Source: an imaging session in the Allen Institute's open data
# Fidgets rouse most inhibitory cells in visual cortex, and a change in the scene holds some back

A mouse shifts its weight, and more than four in five of the inhibitory cells in a patch of its visual cortex light up. It need not go anywhere. In the session described here, a fidget on the spot raised average inhibitory activity two to three times as much as turning the whole visual scene through a right angle.

A change in the scene, which always came with a drop of water, could mask this signal. When a fidget came just after one, about a quarter of the cells barely rose. And beneath these large swings, the inhibitory population kept reporting which motionless pattern was on the screen, with some cells growing more selective as the seconds passed.

## The circuit and the experiment

Inhibitory neurons in the cortex divide their work. Parvalbumin (PV) cells restrain the cell bodies of excitatory neurons, and somatostatin (SST) cells restrain their dendrites. VIP cells mainly inhibit other inhibitory cells, especially SST cells, which inhibit them in return. Layer 1, at the surface, holds further types, including Lamp5 cells. The balance among these classes helps to decide how strongly the cortex answers the eyes.

In this male mouse, nearly four months old, inhibitory neurons of all classes were targeted with the calcium indicator jGCaMP8s. A microscope followed 541 of them in primary visual cortex, about 11 times a second, after possible double sightings were set aside. They lay in eight planes, each 400 µm square, from 36 to 314 µm deep: layer 1, layer 2/3 and roughly its lower border. The label does not distinguish classes, so every cell identity suggested below is a guess. Activity is given as ΔF/F, the percentage by which a cell's fluorescence exceeds its baseline.

The session was the opening stage of training on a change-detection task, in which a head-fixed mouse stands on a wheel facing a stationary, full-screen grating of stripes (Garrett et al., 2020, eLife). Every 6 to 12 seconds the grating turned by 90°, and a drop of water followed about 0.1 s later whatever the mouse did. There were 120 changes in 15 minutes.

The mouse licked within two seconds of each of the first 16 changes, but after only 8 of the last 100. It ran for just 7% of the task, although it was moving in some way for 45%. This is therefore mostly the cortex of a restless animal that has little to do with the water spout.

## A fidget recruits almost every inhibitory cell

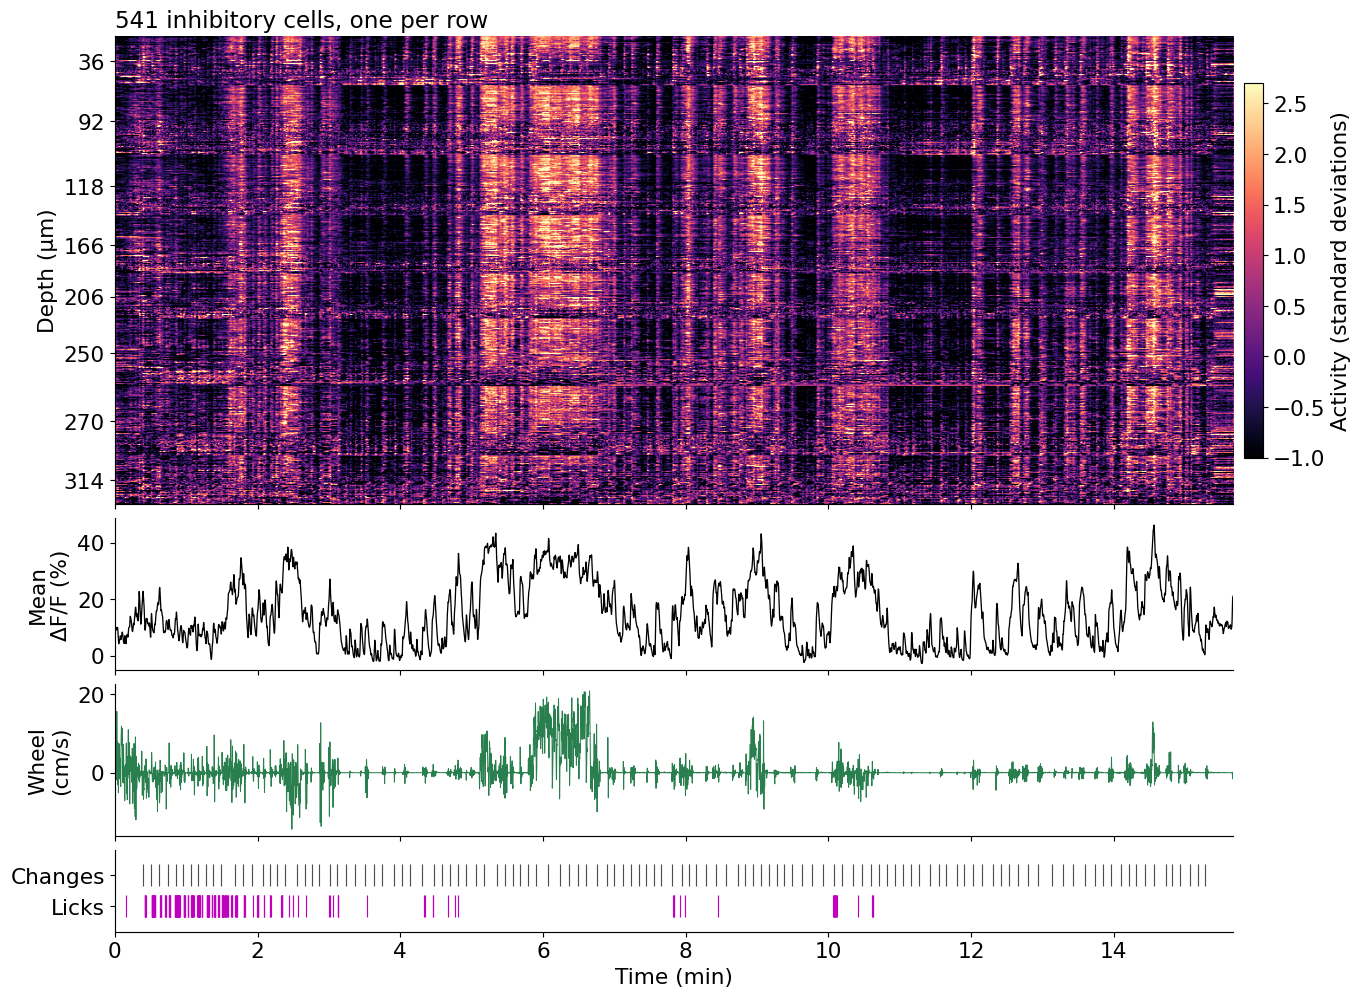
The bright vertical bands in the figure are moments when cells at all depths became active together. One shared rise and fall accounted for 39% of the variance in their activity, and it followed movement. Of the 541 cells, 501 were reliably more active when the mouse moved and only 5 were less active. Mean ΔF/F was about 5% in stillness, 22% during movement on the spot and 33% during running. Movement without travel thus took the population about three fifths of the way to its running level.

The clearest cases were 25 spontaneous fidgets that began from rest, away from any grating change. They typically lasted 3 s and rocked the wheel through 2 cm, for a net 0.3 cm. They excited 452 cells (84%) and lowered 7. The population average rose by about 10% ΔF/F within half a second and peaked at 13% after two seconds, against a peak of 4.6% after a grating change.

Running is known to raise activity in PV, SST and VIP cells during visual stimulation (Pakan et al., 2016, eLife). What stands out here is how little movement was needed and how one-sided the result was. In a survey of excitatory cells that used different criteria, fidgets raised about 26% and lowered 21% (Ramadan et al., 2022, eNeuro).

A shifting brain is an unlikely explanation, since it should dim many cells as it brightens others. A likelier source is a broadcast signal such as acetylcholine, whose fibres in visual cortex report movement in a nearly on-or-off way (Yogesh and Keller, 2024, eLife). The eyes may contribute too, because an eye movement would drag the stripes across the retina. In keeping with that, cells with stronger visual responses had somewhat stronger early fidget responses (rank correlation about 0.2). Neither gaze nor pupil size was available, so movement, arousal and retinal slip cannot be separated.

## A change divides the cells by depth

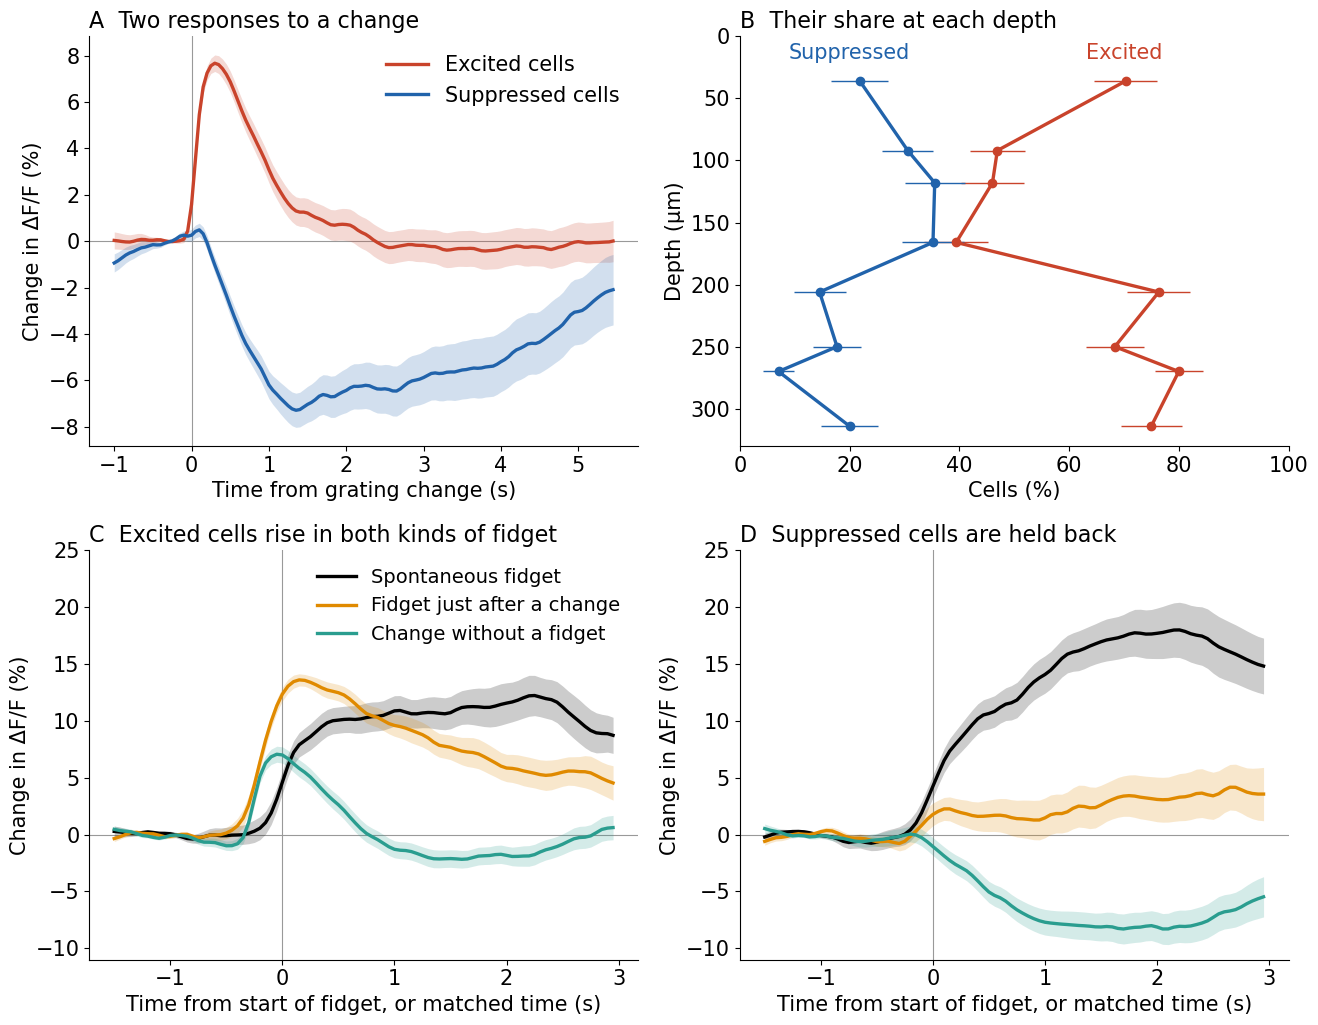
A grating change excited 331 cells (61%), judged against randomly shifted change times. They reached half their peak within 0.1 s, peaked at about 8% ΔF/F at 0.3 s and had fallen halfway back by 0.9 s (panel A; shading and bars show standard errors). Another 119 cells (22%) were suppressed without any reliable initial excitation. They sank by about 7% ΔF/F, reached their lowest point at 1.4 s and took several seconds to recover.

The two responses formed a sandwich (panel B). Excited cells made up 71% of the single layer 1 plane and 74% of the cells at 206–314 µm, but only 43% of those in between, at 92–166 µm. That middle band held the largest share of suppressed cells: 32%, compared with 21% above and 14% below. The average cell's early response there was 1.6% ΔF/F, against 4.8% in layer 1 and 6.2% in the deep planes. The pattern remained among the cells with the cleanest signals.

Neither response needed movement. On 31 trials when the wheel stayed still, excited cells rose by 6.6% ΔF/F. Suppressed cells fell by 7.5%, compared with 0.9% in still periods without a change that began at the same level. Their dip also appeared, in 118 of the 119, before any correction for the glow of surrounding fibres. Excitation did not wear off as licking ceased: it averaged 7.1% ΔF/F over the first 20 changes and 6.9% over the last 20.

One apparent difference between layers did depend on movement. Layer 1 responses took 1.3 s to fall by half, against 0.9 s in the deep planes, but on still trials both took 0.8 s.

The sandwich probably reflects which classes live where. In molecularly identified cells, PV and SST cells that respond to drifting gratings are almost always excited, VIP and Lamp5 cells are mixed, and the rarer Sncg cells are almost always inhibited (Bugeon et al., 2022, Nature). VIP cells follow running closely and are suppressed by high contrast (Millman et al., 2020, eLife). The suppressed cells here fit a VIP or Sncg identity. They were concentrated in upper layer 2/3, had smaller cell bodies than excited cells (median 127 against 154 µm² in cross-section), and gained more from movement (23% against 13% ΔF/F).

## Movement and a change pull against each other

The changes often made the mouse stir. Once the early drinking was over, 24 of 63 movements from rest began within 0.8 s of a change, where chance would put about 7. Nineteen of these were fidgets on the spot, starting a median of 0.31 s after the change. They moved the wheel about as vigorously as the spontaneous ones, which allows a natural comparison (panels C and D). For this comparison the cells were classified afresh from the other trials, giving 290 excited and 154 suppressed cells.

In a spontaneous fidget the two groups set off together, both passing 5% ΔF/F as the wheel began to move. Excited cells then levelled off, while suppressed cells climbed for two seconds.

Around one second in, excited cells had risen by 10% ΔF/F in a spontaneous fidget and 11% in one that followed a change, helped in that case by their own visual response. Suppressed cells rose by 12.5% in a spontaneous fidget but by only 1.5% in a fidget that followed a change (p < 0.0001). The response was smaller in 153 of the 154 cells, and the gap lasted several seconds. It remained when fidgets with licking were left out, and after allowing for wheel motion and starting activity. It was smaller, though still clear, before the correction for surrounding fibres.

Movement still reached these cells. A change without a fidget lowered them by 6% ΔF/F over the same interval, so the fidget added about 8%, a little over half its usual effect. Likewise, eight changes during running took them only from about 54% to 44% ΔF/F, far above rest.

Simple addition of the two influences explains up to half of the gap. The remainder could mean that inhibition has more to remove when the cells are being driven. It could also mean that a triggered fidget carries less internal drive, since even excited cells faded sooner in one, and their estimated firing around one second in was raised only about two fifths as much.

A plausible circuit is that the new grating drives SST cells, which hold down VIP cells just as the movement signal reaches them. If so, the release from inhibition that VIP cells are thought to provide during movement would be weakened for a few seconds after something new appears. No connections were measured here. The water valve also opened with every change, so its sound or the arrival of water may share responsibility with the grating.

## The cells keep track of a motionless pattern

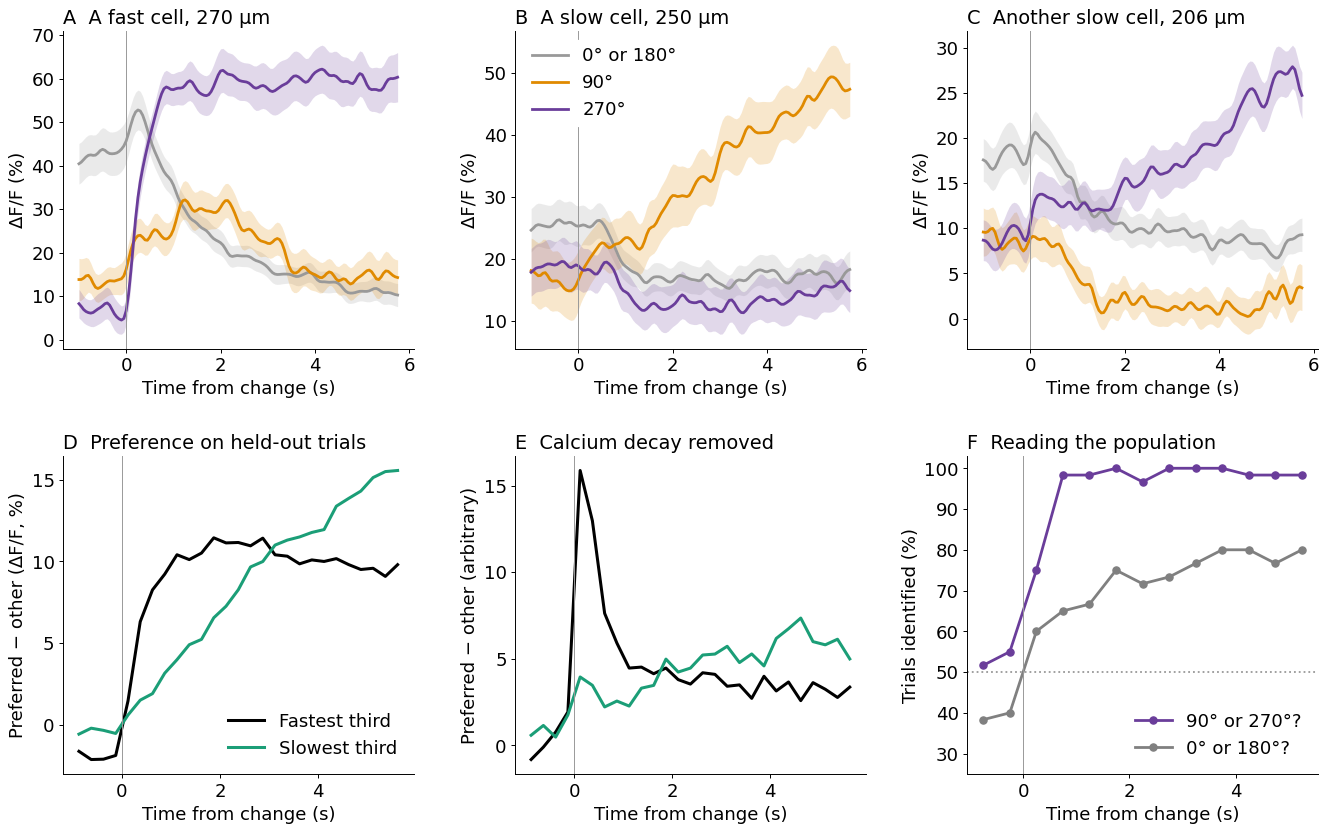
The grating took four angles: 0°, 90°, 180° and 270°. Stationary gratings at 90° and 270° have the same orientation and should differ only in where their light and dark stripes fall. Inhibitory cells are often described as pooling their neighbours' activity indiscriminately, and such pooling should blur this distinction.

Yet from 2.5 to 5.8 s after a change, long after the initial burst, 189 cells (35%) distinguished 90° from 270°. This count allows for movement and the shared rise and fall; 71 cells passed without that allowance. Shuffled trial labels never yielded more than 2. By a similar test, 145 cells distinguished the two orientations, so stripe position seems to matter at least as widely as stripe direction. Panels A to C show three strong examples.

The median difference between the two gratings was 8% ΔF/F, about the size of the average excited cell's burst. Preferences ran both ways, with 109 cells favouring 90° and 80 favouring 270°, and they held between the two halves of the session (correlation 0.67). Selective cells were commoner below 200 µm than above it (42% against 28%). The surrounding tissue also distinguished the gratings, but the difference was about nine times larger in cell bodies, which argues against stray light from the screen.

About five seconds after a change, population activity identified which of the two gratings was showing on all 60 trials, each tested on a readout trained on other trials. That included all 25 on which the mouse was still at the time. Wheel movement alone did no better than chance. Accuracy was already near perfect within the first second (panel F).

The other pair, 0° and 180°, was much less distinct. Only 48 cells separated them, and the population identified 48 of 60 trials. One guess is that the stripes of this pair were vertical, so that sideways eye movements scrambled their position. Another is that their edges simply fell less favourably on this patch of cortex.

The likely source of the preference is steady input from pathways that signal light or dark at one place in the visual field. Mouse visual cortex contains domains biased towards one or the other (Tring et al., 2022, Nature Communications). Here, though, cells with opposite preferences were largely intermingled, with only a weak gradient across the field (correlation 0.16). Individual inhibitory cells appear to sample their inputs selectively enough to retain the difference.

## Some preferences take seconds to build

The selective cells did not share one time course. The 90 most selective were ranked by speed on half of the trials and measured on the rest (panel D). The fastest third reached half of their greatest preference in 0.4 s and then held steady near 10% ΔF/F. The slowest third needed 2.4 s. Their preference grew from 3.5% ΔF/F at about one second to 15% at about five, and showed no clear plateau before the next change could arrive. A cell's tendency to climb was consistent between the halves of the session (rank correlation 0.61).

Calcium accumulates, so steady firing can look like a ramp. That probably explains part of the climb, since the slow cells' preference also faded more slowly once the grating changed, halving in 1.1 s against 0.3 s. Yet with calcium decay mathematically removed, it still grew 2.3-fold (panel E). The fast cells' opening burst in that panel is less secure, and vanishes if their calcium clears quickly. The slow cells were also capable of quick signals: at a fidget they reached half their peak in 0.08 s, just as the fast cells did.

So some inhibitory cells describe a new scene at once, and others join them over several seconds. Other work has found that during sustained stimulation most SST cells weaken while PV and VIP cells strengthen (Heintz et al., 2022, Nature Communications). The climb seen here was specific to one arrangement of stripes. It could arise if a cell received steady, selective excitation while the inhibition holding it back gradually tired.

## Shared activity spans the whole patch

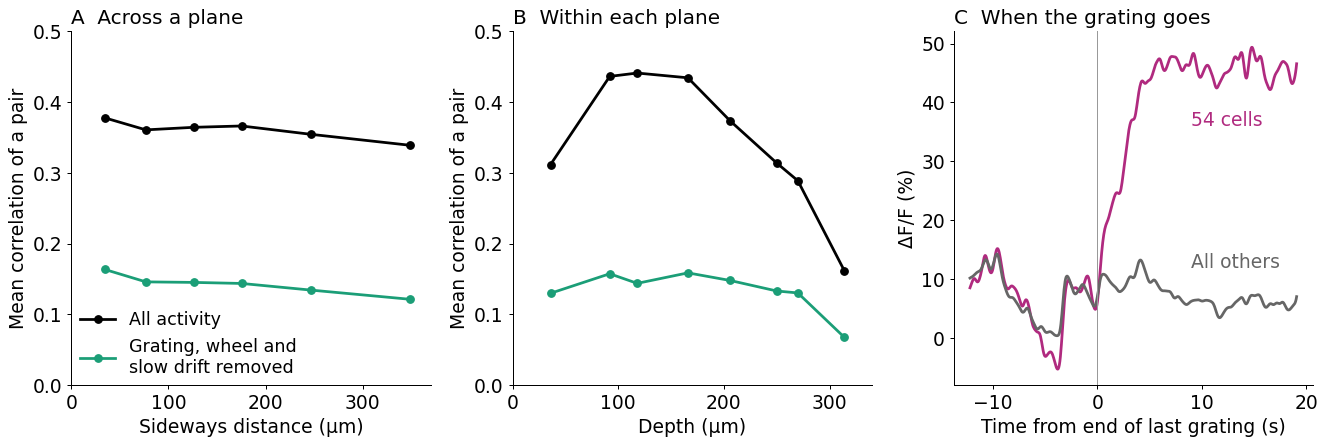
Two cells in the same plane were almost as alike when far apart as when adjacent. Their activity correlated at 0.38 within 50 µm and 0.34 beyond 300 µm (panel A). The planes themselves differed more (panel B). Pairs correlated at 0.44 in upper layer 2/3, 0.31 in layer 1 and 0.16 in the deepest plane, which was also the noisiest. Cells separated vertically by 200 µm or more correlated at only 0.25, but mostly because such pairs always involved the weakly correlated top or bottom plane.

Removing what the gratings, the wheel and slow drift could explain cut the average correlation from 0.34 to about 0.13. In what remained, suppressed cells were more closely tied to one another (0.20) than excited cells were (0.13), or than mixed pairs (0.12). Sharply bounded teams did not emerge, however. Groups drawn from one half of the session matched those from the other half only weakly.

This is the arrangement expected if widely branching inputs reach the whole patch, and each class of cell weighs them differently. Some of the remaining correlation probably reflects arousal and small movements that the wheel missed.

## A tenth of the cells surge when the grating ends

Imaging continued for 20 s after the last grating, presumably with a blank screen, while the mouse sat still. Over about five seconds, 54 cells (10%) climbed far above their usual resting range and stayed there (panel C). They averaged 46% ΔF/F, compared with about 4% during earlier stillness and 27% during running. The other cells changed little on average.

If the suppressed cells simply disliked contrast, they should have been the ones released. Yet a cell's response to a change said little about its response now: 13% of suppressed cells and 15% of excited cells rose by more than 20% ΔF/F. This happened only once, and the 54 cells were picked out from that same event. They also showed little special decline when the first grating appeared, so a rebound after 15 minutes of stimulation is as plausible as a lasting preference for a blank screen.

## What the session adds up to

In this one mouse, inhibition in visual cortex carried three overlapping signals. A nearly universal one reported that the animal was moving. A brief one marked a change in the scene, exciting most cells in layer 1 and the deep planes while opposing the movement signal in a minority concentrated between them. A lasting one, different from cell to cell, reported the arrangement of the stripes.

All three were present at the opening stage of training, in an animal that soon all but stopped licking, so they are unlikely to depend on skill at the task. The most direct test of the proposed circuit would be to identify the suppressed cells molecularly, and to ask whether silencing SST cells restores their response to a fidget that follows a change.

